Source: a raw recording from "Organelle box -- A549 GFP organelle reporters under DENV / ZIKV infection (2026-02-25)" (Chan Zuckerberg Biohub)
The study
Live A549 human lung adenocarcinoma cells, each well carrying one GFP-tagged organelle marker, were imaged in 3D every 6 h on a spinning-disk confocal: two uninfected wells, one with Dengue virus and one with Zika virus. With this marker there are 17 uninfected, 9 Dengue and 8 Zika fields.

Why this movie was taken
It is one uninfected control field (well B3) in a systematic collection for comparing organelles with and without infection; it was not picked for any event. Left: GFP-tagged NCLN, a marker for endoplasmic reticulum, as the archive's maximum projection, which may not span the cells' whole depth; gamma 0.7, and the brightest parts can saturate. Right: the same field in label-free phase, reconstructed from brightfield, one plane. Nuclei and membranes have no channel here. 0.352 µm per pixel. Only 4 frames, at 0, 6, 12 and 18 h after the first frame, so cells can move, divide or detach unseen between frames. Contrast is fixed; no correction for bleaching, drift or focus was added.

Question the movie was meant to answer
In uninfected cells, what do the ER reporter's distribution and brightness, and the cells' shape, number and arrangement, look like over 18 h, and does anything change?

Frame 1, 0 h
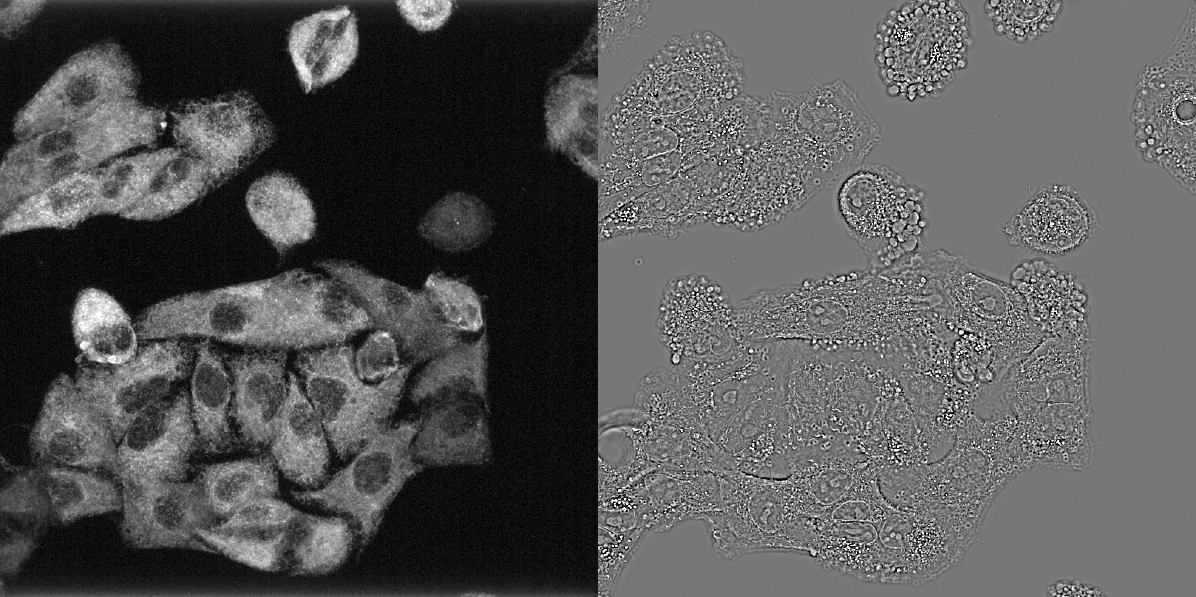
These A549 cells are lung epithelial tumour cells that grow as adherent islands, and each carries GFP-tagged NCLN (nicalin). From other work, NCLN is an ER membrane protein that joins TMEM147 and NOMO in a complex beside the Sec61 translocon, where it helps ribosomes insert multi-spanning proteins into the membrane [PMC7505659]. Its signal should therefore follow the ER, including the nuclear envelope. Dengue and Zika viruses build their replication sites from ER membrane [PMC11852961], so this uninfected field shows how much ER and cell shape vary without a virus.

At the start, the ER fills the cytoplasm of the spread cells, leaves the nuclei dark and outlines several with a faint rim. It is dense around the nuclei and opens into a lacy meshwork at thin margins, best seen in the cell at the free edge of the upper cluster. Brightness differs between neighbours, probably through reporter expression and cell thickness.

Most cells are flat and packed into a large island and a smaller cluster, with open substrate between. Several rounded cells sit alone or on the island's edge, many covered in bleb-like protrusions in phase. The brighter lone cell above the island keeps a nuclear outline and nucleolus, and the bright cell on the island's left keeps an NCLN-dark nucleus, so neither is in mid-mitosis; they could be poorly attached, newly settled or dying. One small rounded cell inside the island is already granular and lobed, with NCLN concentrated in its rim. Blebbing here cannot be attributed to infection.

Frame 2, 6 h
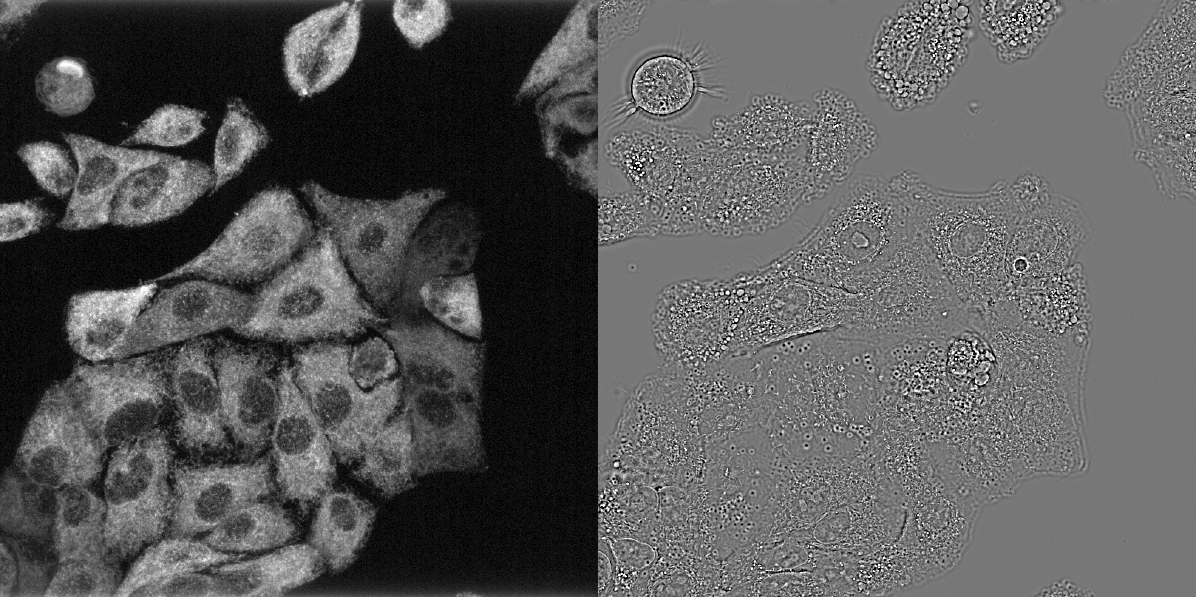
The cells rearranged over these 6 h while their ER kept its organisation: NCLN still fills the cytoplasm and leaves nuclei dark, and its mean level over ER-filled areas barely changed. The island spread at its upper and lower margins, by about 20 µm in places along the top. The two lone rounded cells above it probably flattened close to where they sat, so that the island's advancing edge met them: a dim, nucleated spread cell now lies almost on the dim one's old place, and a bright spread cell about 15 µm from the bright one's. The bright blebbed cell on the island's left has become angular as it spreads, which argues against death for that one. The rounded, lobed cell inside the island persists.

In the upper cluster, cell bodies have narrowed and separated in the NCLN view, yet phase still shows material bridging some gaps, so thin, ER-poor margins probably remain. The spread cell at the cluster's top has gone, and a smooth sphere about 20 µm wide sits there instead, tethered by fine radiating retraction fibres, with NCLN concentrated in a cap. That cell has probably rounded up. Phase shows no clear nuclear outline inside it, unlike the lone cell at 0 h, so mitosis is likely. In other work, cells entering mitosis dismantle their focal adhesions, round up and leave retraction fibres [PMC9106588]. Detachment remains possible without a DNA label.

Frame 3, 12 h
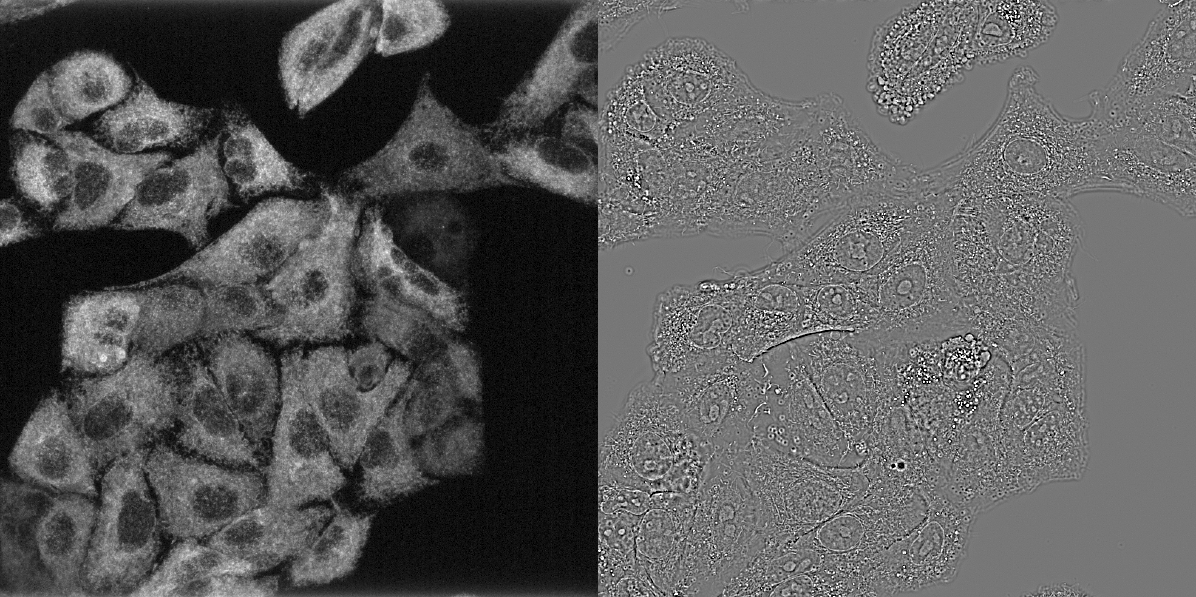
Most of the separate groups have joined into one sheet, as cells crawled across open substrate and met; the blebbed group at the top still stands apart. The upper cluster now touches the main island, and a triangular cell, probably the moderately dim one from the island's upper edge, bridges to the group on the right. Phase shows continuous cell material at these junctions where NCLN is sparse, supporting thin, ER-poor margins.

The spherical cell has gone, and two flattened, nucleated cells lie near its place, taking the upper cluster from seven visible cells to eight. Mitosis followed by respreading now looks likelier than detachment, although the two differ in NCLN brightness and need not be sisters. In the island's upper row, a cell dimmer than its immediate neighbours has been replaced by two cells of similar brightness, each with its own nucleus; they are probably sisters that shared the parent's reporter.

Some bright cells show paired or lobed dark nuclear areas, perhaps from recent or incomplete division, though overlap could mimic this. The rounded cell inside the island is still granular and irregular in phase and has lost its bright NCLN rim, so it is possibly degenerating. NCLN otherwise keeps its perinuclear-to-lacy distribution. Its mean over ER-filled areas is about a tenth lower than at 6 h, as more of the field fills with thin, spread cells; the bright cell on the island's left dimmed as it broadened. Spreading probably explains much of this, though bleaching was not corrected.

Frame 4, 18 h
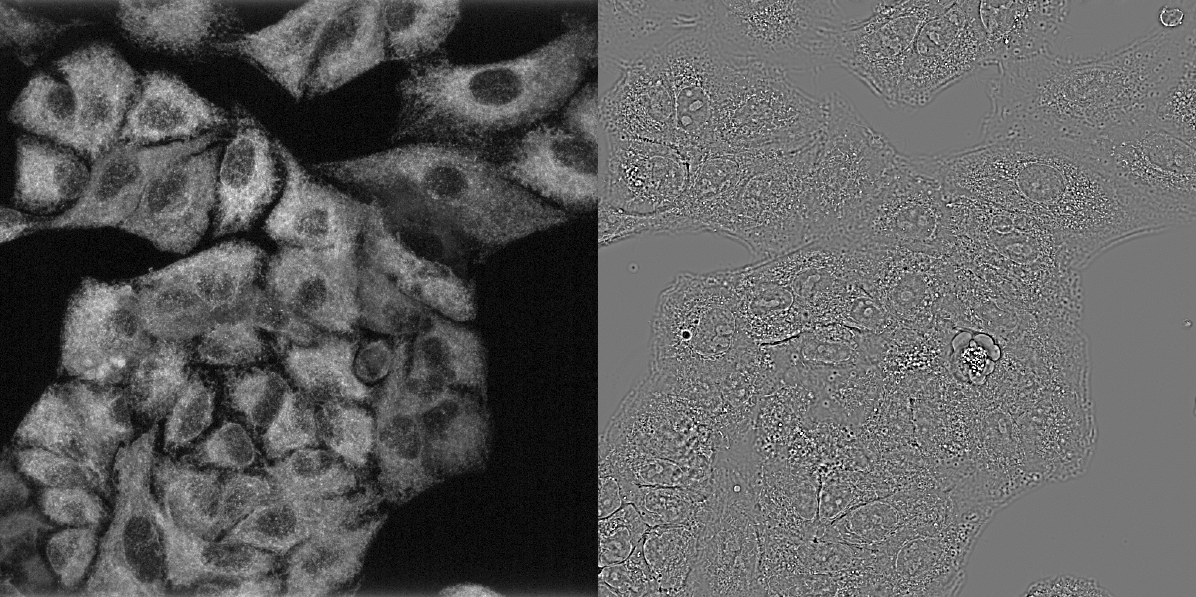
The sheet became more continuous and more crowded over these 6 h, and cells now cover about 82% of the field, up from 75%. The junction between the upper cluster and the island widened as cells filled the notch, and the bridging cell lost its pointed protrusion and lengthened along the free edge. The blebbed group above flattened into smooth-margined cells, so its blebbing was reversible.

In the lower island, many broad cells gave way to smaller, closely packed NCLN-filled bodies. Division and crowding probably both contribute: where one large nucleus lay at 12 h, two smaller nuclei now abut a straight cleft in phase, probably new sisters. No mitosis was caught, and 6 h gaps prevent secure lineages. Phase shows cell material across most of the dark seams between bodies, and seams take up no more of the lower island than before, so these are probably thin, ER-poor margins rather than lost contacts.

The rounded island cell was lobed from the start, but its smooth blebs are now larger around a compact granular core, and its NCLN has dimmed further. This strengthens the case for death, possibly with extrusion; a spread granular cell lies beside it.

NCLN still runs from dense perinuclear ER to lacy edges, and dim cells remain beside bright ones. Its mean level held from 12 to 18 h, so over 18 h cell arrangement changed far more than ER organisation or brightness.

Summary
A549 cells crawl, attach and divide on open substrate while keeping their ER organisation. From other work, NCLN belongs to an ER complex that helps insert multi-spanning membrane proteins [PMC7505659], so its GFP tag reports ER distribution. At 0 h the cells formed a large island, a smaller cluster and several isolated, often blebbed cells, with ER dense around dark nuclei and lacy at thin margins. By 6 h the island had spread above and below and met lone cells that had probably flattened nearby, and a smooth sphere on retraction fibres, where a spread cell had been, suggested mitosis. By 12 h most groups had met, and two flattened cells lay near where the sphere had been, perhaps its daughters. By 18 h the junctions were broader, the previously blebbed group was smooth, and smaller, closely packed cell bodies filled the lower island. One rounded cell, granular and lobed from the start, stayed within the island, lost its bright NCLN rim and grew larger blebs, so it is probably dying.

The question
The movie answers partly. NCLN keeps a perinuclear-to-lacy distribution in all four frames, with strong, lasting differences between cells. Its mean over ER-filled areas fell about 12%, mostly between 6 and 12 h, while the summed signal in view rose. Three other uninfected fields showed falls of about 4 to 13% over 18 h. Spreading of thin cells explains this better than loss of ER, but bleaching was not corrected and a maximum projection does not measure total protein. Shape changes from rounded or broad toward spread, joined and, in the lower island, compact; compare 0 with 18 h. Cells cover about 63, 69, 75 and 82% of the field in turn, and visible cells rise from roughly 35 to 50 by eye, through probable division and perhaps immigration. Separate groups merge at 12 h and consolidate at 18 h. One field, 6 h gaps and no nuclear or membrane label leave division, death and migration rates unresolved.

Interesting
1. ER-poor borders. Cell material spans many NCLN-dark seams, clearly in the upper cluster at 6 h and the lower island at 18 h. Thin lamellae may exclude most ER, or their ER may lie outside the projected planes. I am fairly confident of the mismatch, less of its cause. A membrane dye, a second ER marker and full z-stacks would test it.

2. Lasting brightness differences. The dim cells along the island's straight side kept nearly the same low NCLN level for 18 h, less than half that of typical neighbours. Elsewhere, a cell of intermediate brightness was replaced at 12 h by two of similar level. Reporter level may be inherited, but thickness also matters: the bright cell on the island's left dimmed by about a quarter as it spread. Confidence is moderate. Frequent imaging with a nuclear label, plus measurement of NCLN per cell, would test it.

3. A stationary free edge. The straight margin beside these dim cells stayed within about 4 µm for 18 h, while the upper margin advanced about 20 µm in the first 6 h alone. A substrate boundary or a contractile edge could hold it, but the bridging cell extended beyond the same line farther up, so any boundary must be local. I am confident it stayed put, but the cause is a guess. Imaging actin and myosin, and inspecting or recoating the substrate, could separate these.

